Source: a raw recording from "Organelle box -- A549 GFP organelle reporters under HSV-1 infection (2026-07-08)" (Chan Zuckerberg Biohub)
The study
Live A549 human lung adenocarcinoma cells, each well carrying one GFP-tagged organelle marker, were left uninfected or infected with mCherry-tagged herpes simplex virus 1 at MOI 3 and imaged on a spinning-disk confocal. The collection pairs organelle, label-free, nuclear and virus signals under both conditions.

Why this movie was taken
It is one uninfected control field (well D4) of 18 control and 32 infected fields filmed with this marker; nobody chose it for what it shows, and it may be uneventful. Top left: GFP-PEX3, marking peroxisomes, as a maximum projection that may not span the cells' whole depth. Top right: label-free phase, one plane. Bottom left: virus mCherry channel, one plane; no virus was added to this well. Bottom right: Hoechst (DNA), one plane. Seven frames, at 0, 3, 6, 9, 12, 15 and 18 h after virus was added to the infected wells; 0.351 µm per pixel. Cells can move, divide or detach unseen between frames. Contrast is fixed, fluorescence has gamma 0.7 and bright parts can saturate; bleaching, drift and focus are uncorrected.

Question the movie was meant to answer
Without virus, do the distribution and brightness of the peroxisome marker, the nuclei, cell number and cell shape change over 18 h, giving a baseline for the infected fields?

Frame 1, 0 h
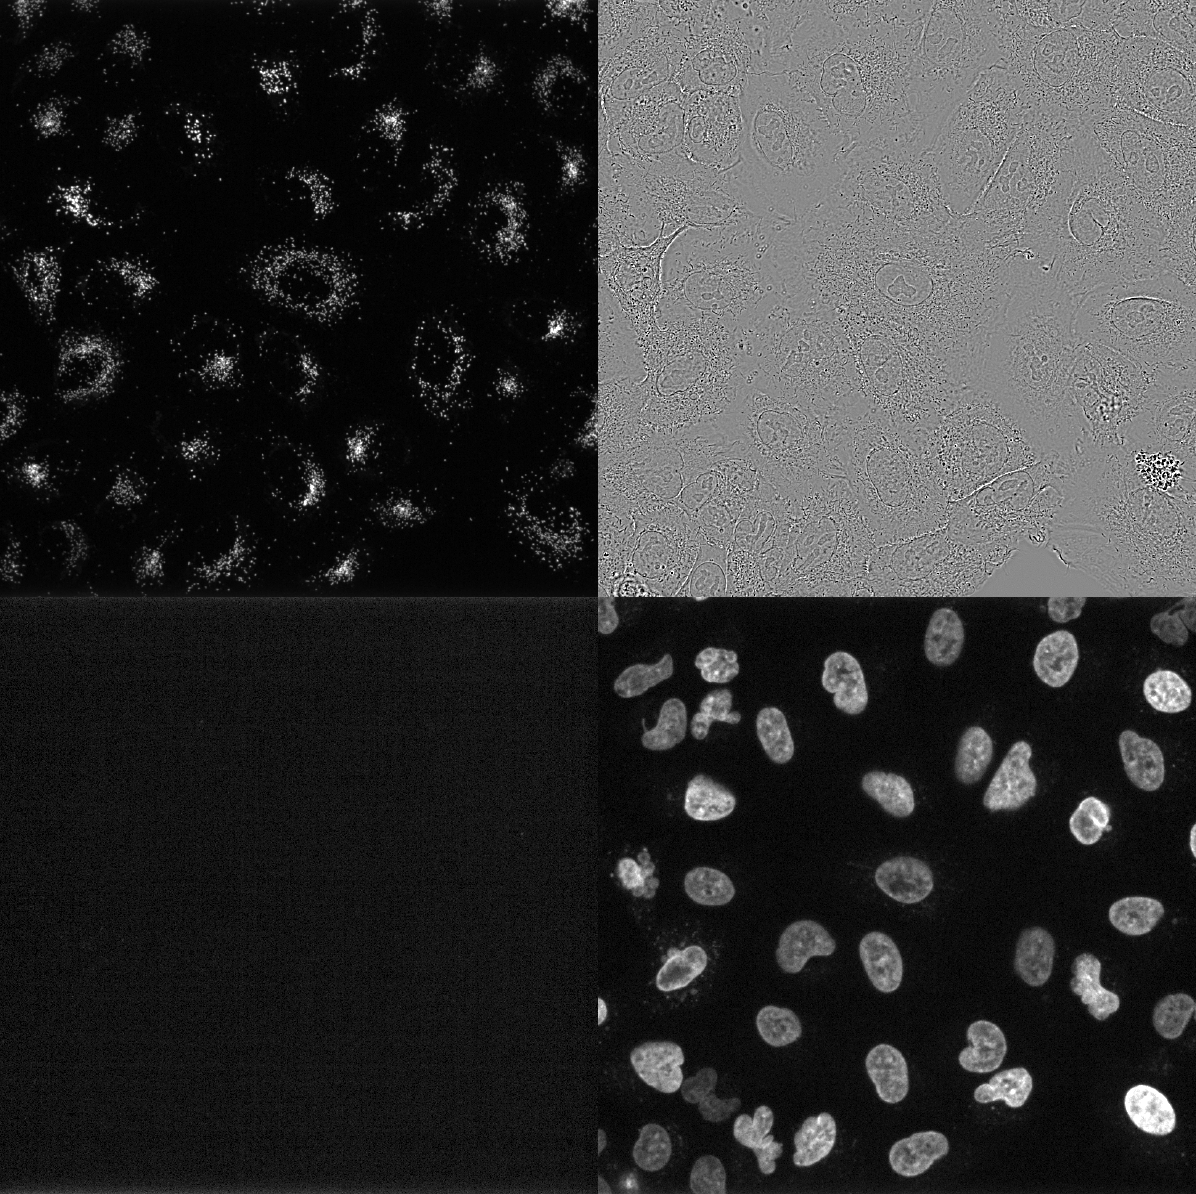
These A549 cells, a lung adenocarcinoma line, form a loose, flat sheet in which each cell carries peroxisomes: small single-membrane organelles that oxidise very-long-chain fatty acids, make ether-lipid precursors and handle hydrogen peroxide. PEX3 sits in their membrane and recruits PEX19 carrying new membrane proteins (PMC10995880), so GFP-PEX3 reports where peroxisomes are, not how active they are. In other work, peroxisomes also host the antiviral adaptor MAVS, whose signalling HSV-1 dampens (PMC5320731), and HSV-1 increases their number (PMC9366835), probably to supply lipid for viral envelopes. This well asks how much the organelles, nuclei and cell number drift without virus.

At the start, nearly every cell holds many separate puncta. In many cells they crowd to one side of the nucleus, probably around the centrosome, where dynein carries cargo along microtubules; in a few larger cells they ring the nucleus more loosely. The mCherry channel is empty, as expected. Most cells are spread, with bare gaps between some, and most of the roughly 45 nuclei are smooth interphase ovals with no clear mitotic figures. Several, however, are deeply lobed or budded before any time-course effect; earlier faulty divisions in this aneuploid line are one plausible cause, a very recent mitosis or stress others. One compact, refractile clump is probably a dying cell or its remains.

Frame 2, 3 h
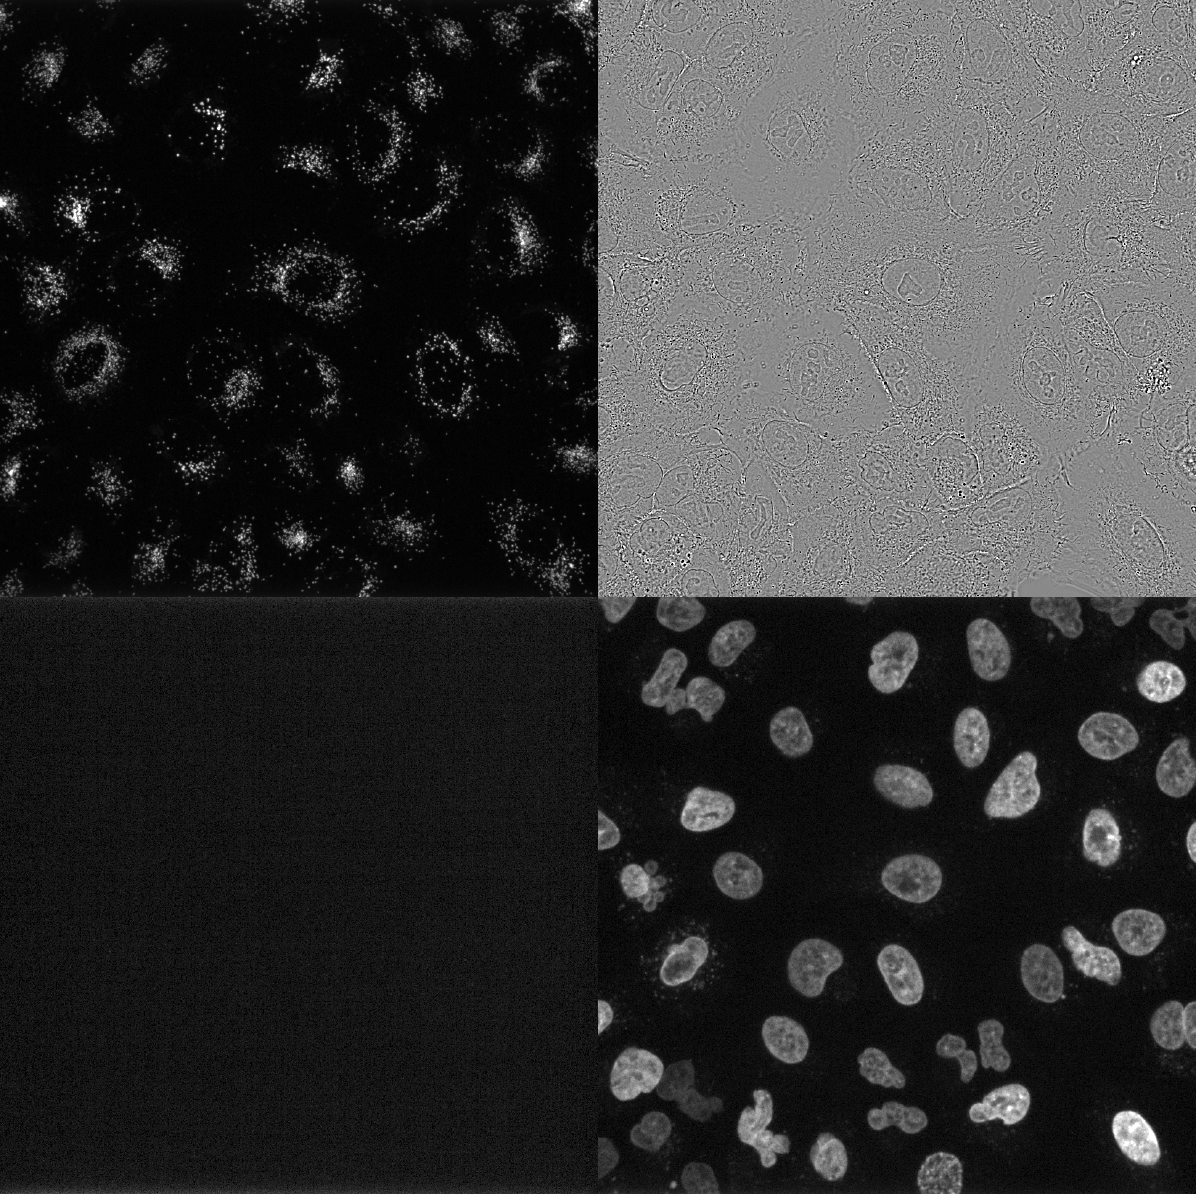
The uninfected cells are cycling. In the lower middle of the sheet, where two larger nuclei lay, there are now four small, lobed ones, so two cells probably divided unseen within these 3 h, although migration could account for some of the change. Each small nucleus has its own peroxisome cluster, two compact and two faint. Peroxisomes cannot readily be made afresh in minutes, so daughters usually inherit them from the mother, and uneven sharing could explain the difference, as could focus or packing.

The four new nuclei show that lobing can follow recent division, since the envelope can re-form unevenly around chromosomes. One lobed nucleus elsewhere has become smoother, while others remain deeply lobed. A nucleus at the lower edge has turned coarsely speckled, possibly early prophase, and the tight peroxisome cluster seen beside it at 0 h has loosened into an arc of puncta.

Cells have spread into much of the lower gap. Elsewhere peroxisomes remain separate puncta, shifting around the nucleus without an obvious change in brightness.

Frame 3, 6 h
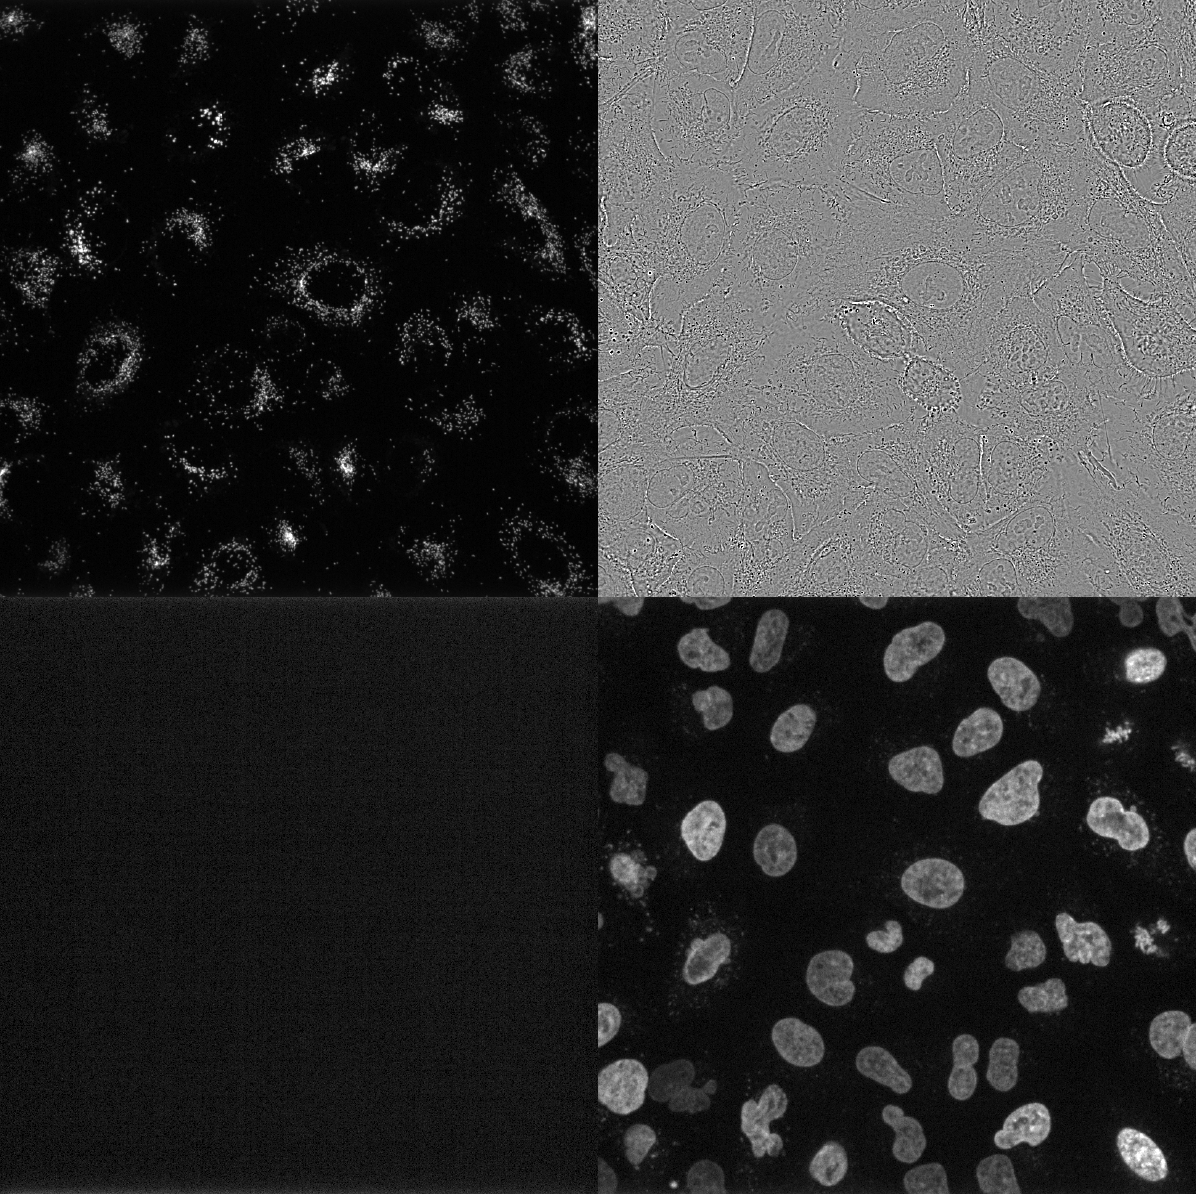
Several cells are dividing at once. Two oval nuclei, one just below the centre and one to its right, have each been replaced by a smaller pair. The first daughter pair is still rounded and joined by a narrow neck, so cytokinesis is nearly complete; the other has spread out. In the latter, the mother's peroxisome ring has become two clusters, supporting inheritance of existing organelles. The speckled nucleus at the lower edge is also gone, with two smooth nuclei there that are probably its daughters.

Near the right side, two more cells have rounded, with condensed chromosomes, one plate-like and probably near metaphase. A third mitotic cell has chromosome clumps lying apart, either still congressing or misaligned, which one plane cannot settle. In the plate-bearing cell the earlier peroxisome crescent has loosened into faint scattered puncta, and in the third a tight cluster has opened into a broad arc, probably because the interphase microtubule array has been rebuilt as a spindle. Part of the fainter look could come from rounding, which may lift peroxisomes out of the projected depth.

The four small nuclei from 3 h are now larger and smoother, strengthening the case that they were new daughters. A few deeply lobed nuclei persist, so not all lobing is post-mitotic. The mCherry channel remains empty.

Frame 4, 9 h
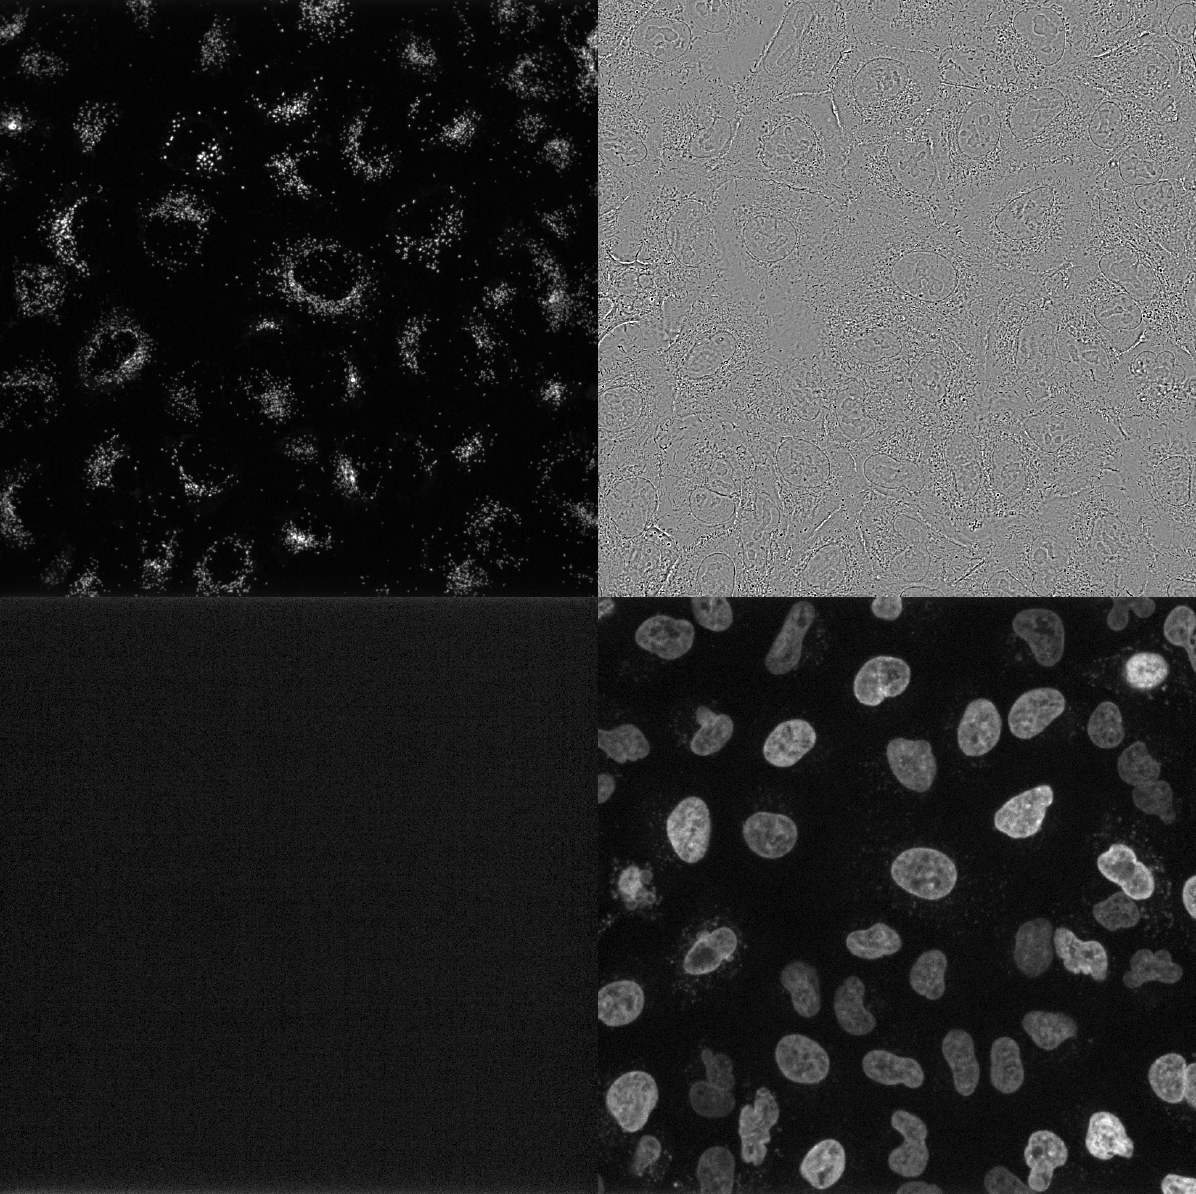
The divisions seen at 6 h have finished: the cells that were in mitosis have returned to interphase, and no rounded cells or condensed plates are in view at this time point. Where the condensed chromosomes lay on the right there are now several smaller, faint nuclei, most likely daughters with decondensed DNA, although exact pairing is uncertain after 3 h. One is deeply multilobed near the site of the separated chromosome clumps, as expected if lagging chromosomes were enclosed unevenly; the link is inferred.

The notched nucleus left of the earlier necked pair has been replaced by two smaller ones, probably through another unseen division. Its peroxisomes are now two groups, again favouring inheritance. The necked pair has flattened and its nuclei have enlarged. Near the former clumped-chromosome cell, the open arc of puncta has given way to two compact clusters, suggesting that rebuilt microtubules are gathering peroxisomes again.

Non-dividing cells largely keep their rings and crescents, including the large central ring, so most redistribution here accompanies cell division. The virus channel stays empty.

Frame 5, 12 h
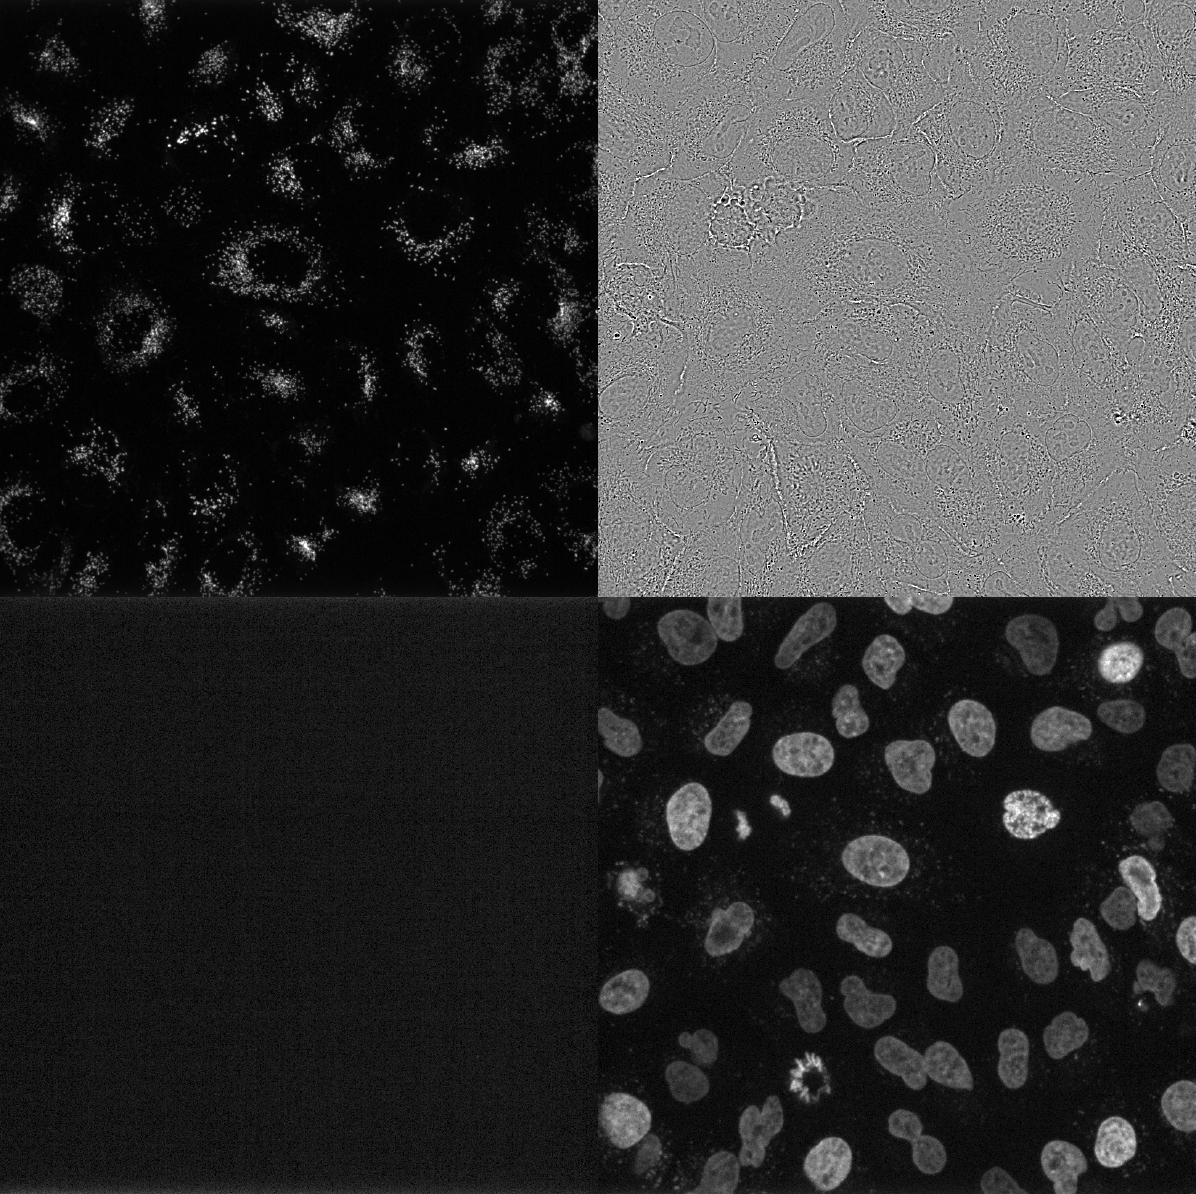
These uninfected cells keep cycling asynchronously, and 12 h catches several mitotic stages. Left of the large central ring, an interphase nucleus has become two compact, separated chromosome masses in late anaphase or telophase. The cell is rounded and blebbing in phase, as in vigorous cortical contraction. Its earlier peroxisome ring has become faint, dispersed puncta in two groups, one around each mass, so existing organelles are being partitioned before daughter nuclei re-form. Only about a quarter of the mother's 9 h GFP signal is visible, probably because the rounded cell stands partly outside the projected depth. In HEK293 and HeLa cells mitotic peroxisomes cluster at the spindle poles (PMC2633614); no pole marker tests that here.

Right of centre, a pear-shaped nucleus has condensed into coarse threads, consistent with prophase, yet its peroxisomes keep the crescent they had at 9 h. In the lower part of the sheet, chromosomes form an open rosette, probably prometaphase viewed along the spindle axis; its puncta are looser than before but still mostly to one side. The interphase arrangement may therefore outlast chromosome condensation, though two cells cannot fix the order.

A notched nucleus near the top has probably divided unseen into two smaller ones. At the left, a cell with a clumped, budded nucleus still holds its peroxisomes, now in a round field. Virus signal remains absent.

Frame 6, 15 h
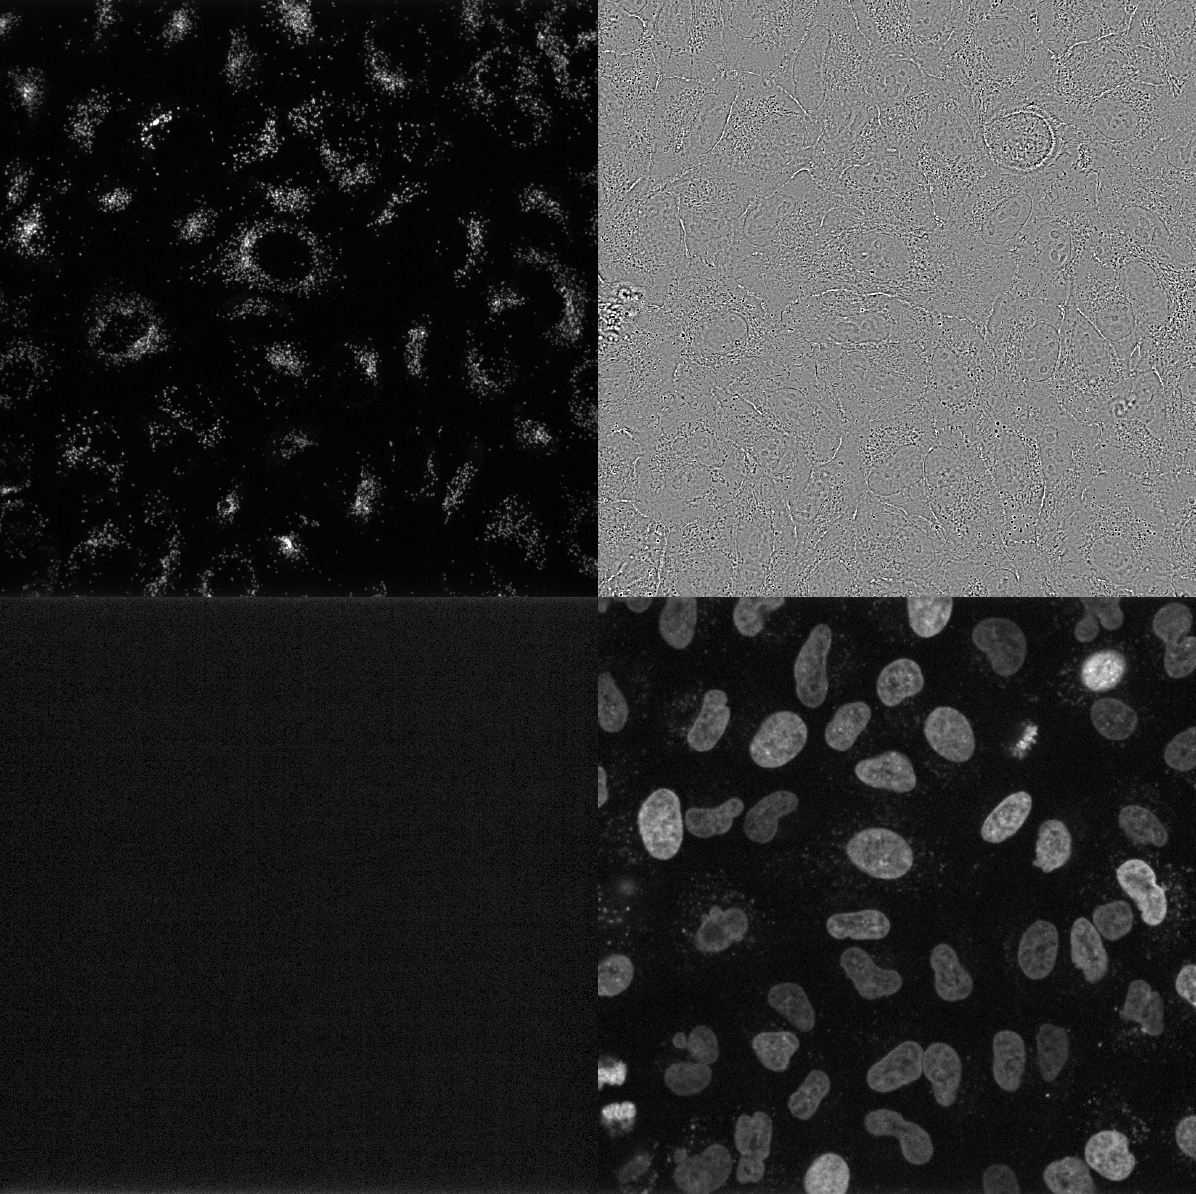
The mitoses caught at 12 h have finished, completing the peroxisome cycle. The anaphase cell's chromosome masses have re-formed as two curved interphase nuclei in flattened daughters, and its faint, dispersed puncta have gathered into a compact cluster beside each, probably by dynein on rebuilt microtubules. The two clusters are nearly equal in GFP and together match what the mother held at 9 h, so the faintness at 12 h was not organelle loss. The prophase nucleus has given way to two smaller ones, and its peroxisome crescent to two groups; the rosette has probably also yielded two daughters.

Division continues elsewhere. Near the upper right, an interphase nucleus has become a metaphase plate in a rounded cell, and its bright peroxisome cluster has broken into faint, scattered puncta, again with only about a quarter of the earlier signal in the projection. At the left edge, two separated chromosome masses are probably in anaphase.

A cell at the left has probably died within these 3 h: its clumped, budded nucleus amid a round field of peroxisomes is now a blurred trace, with refractile remains and little GFP. Cell loss therefore belongs in the baseline. The large central ring persists, and virus signal remains absent.

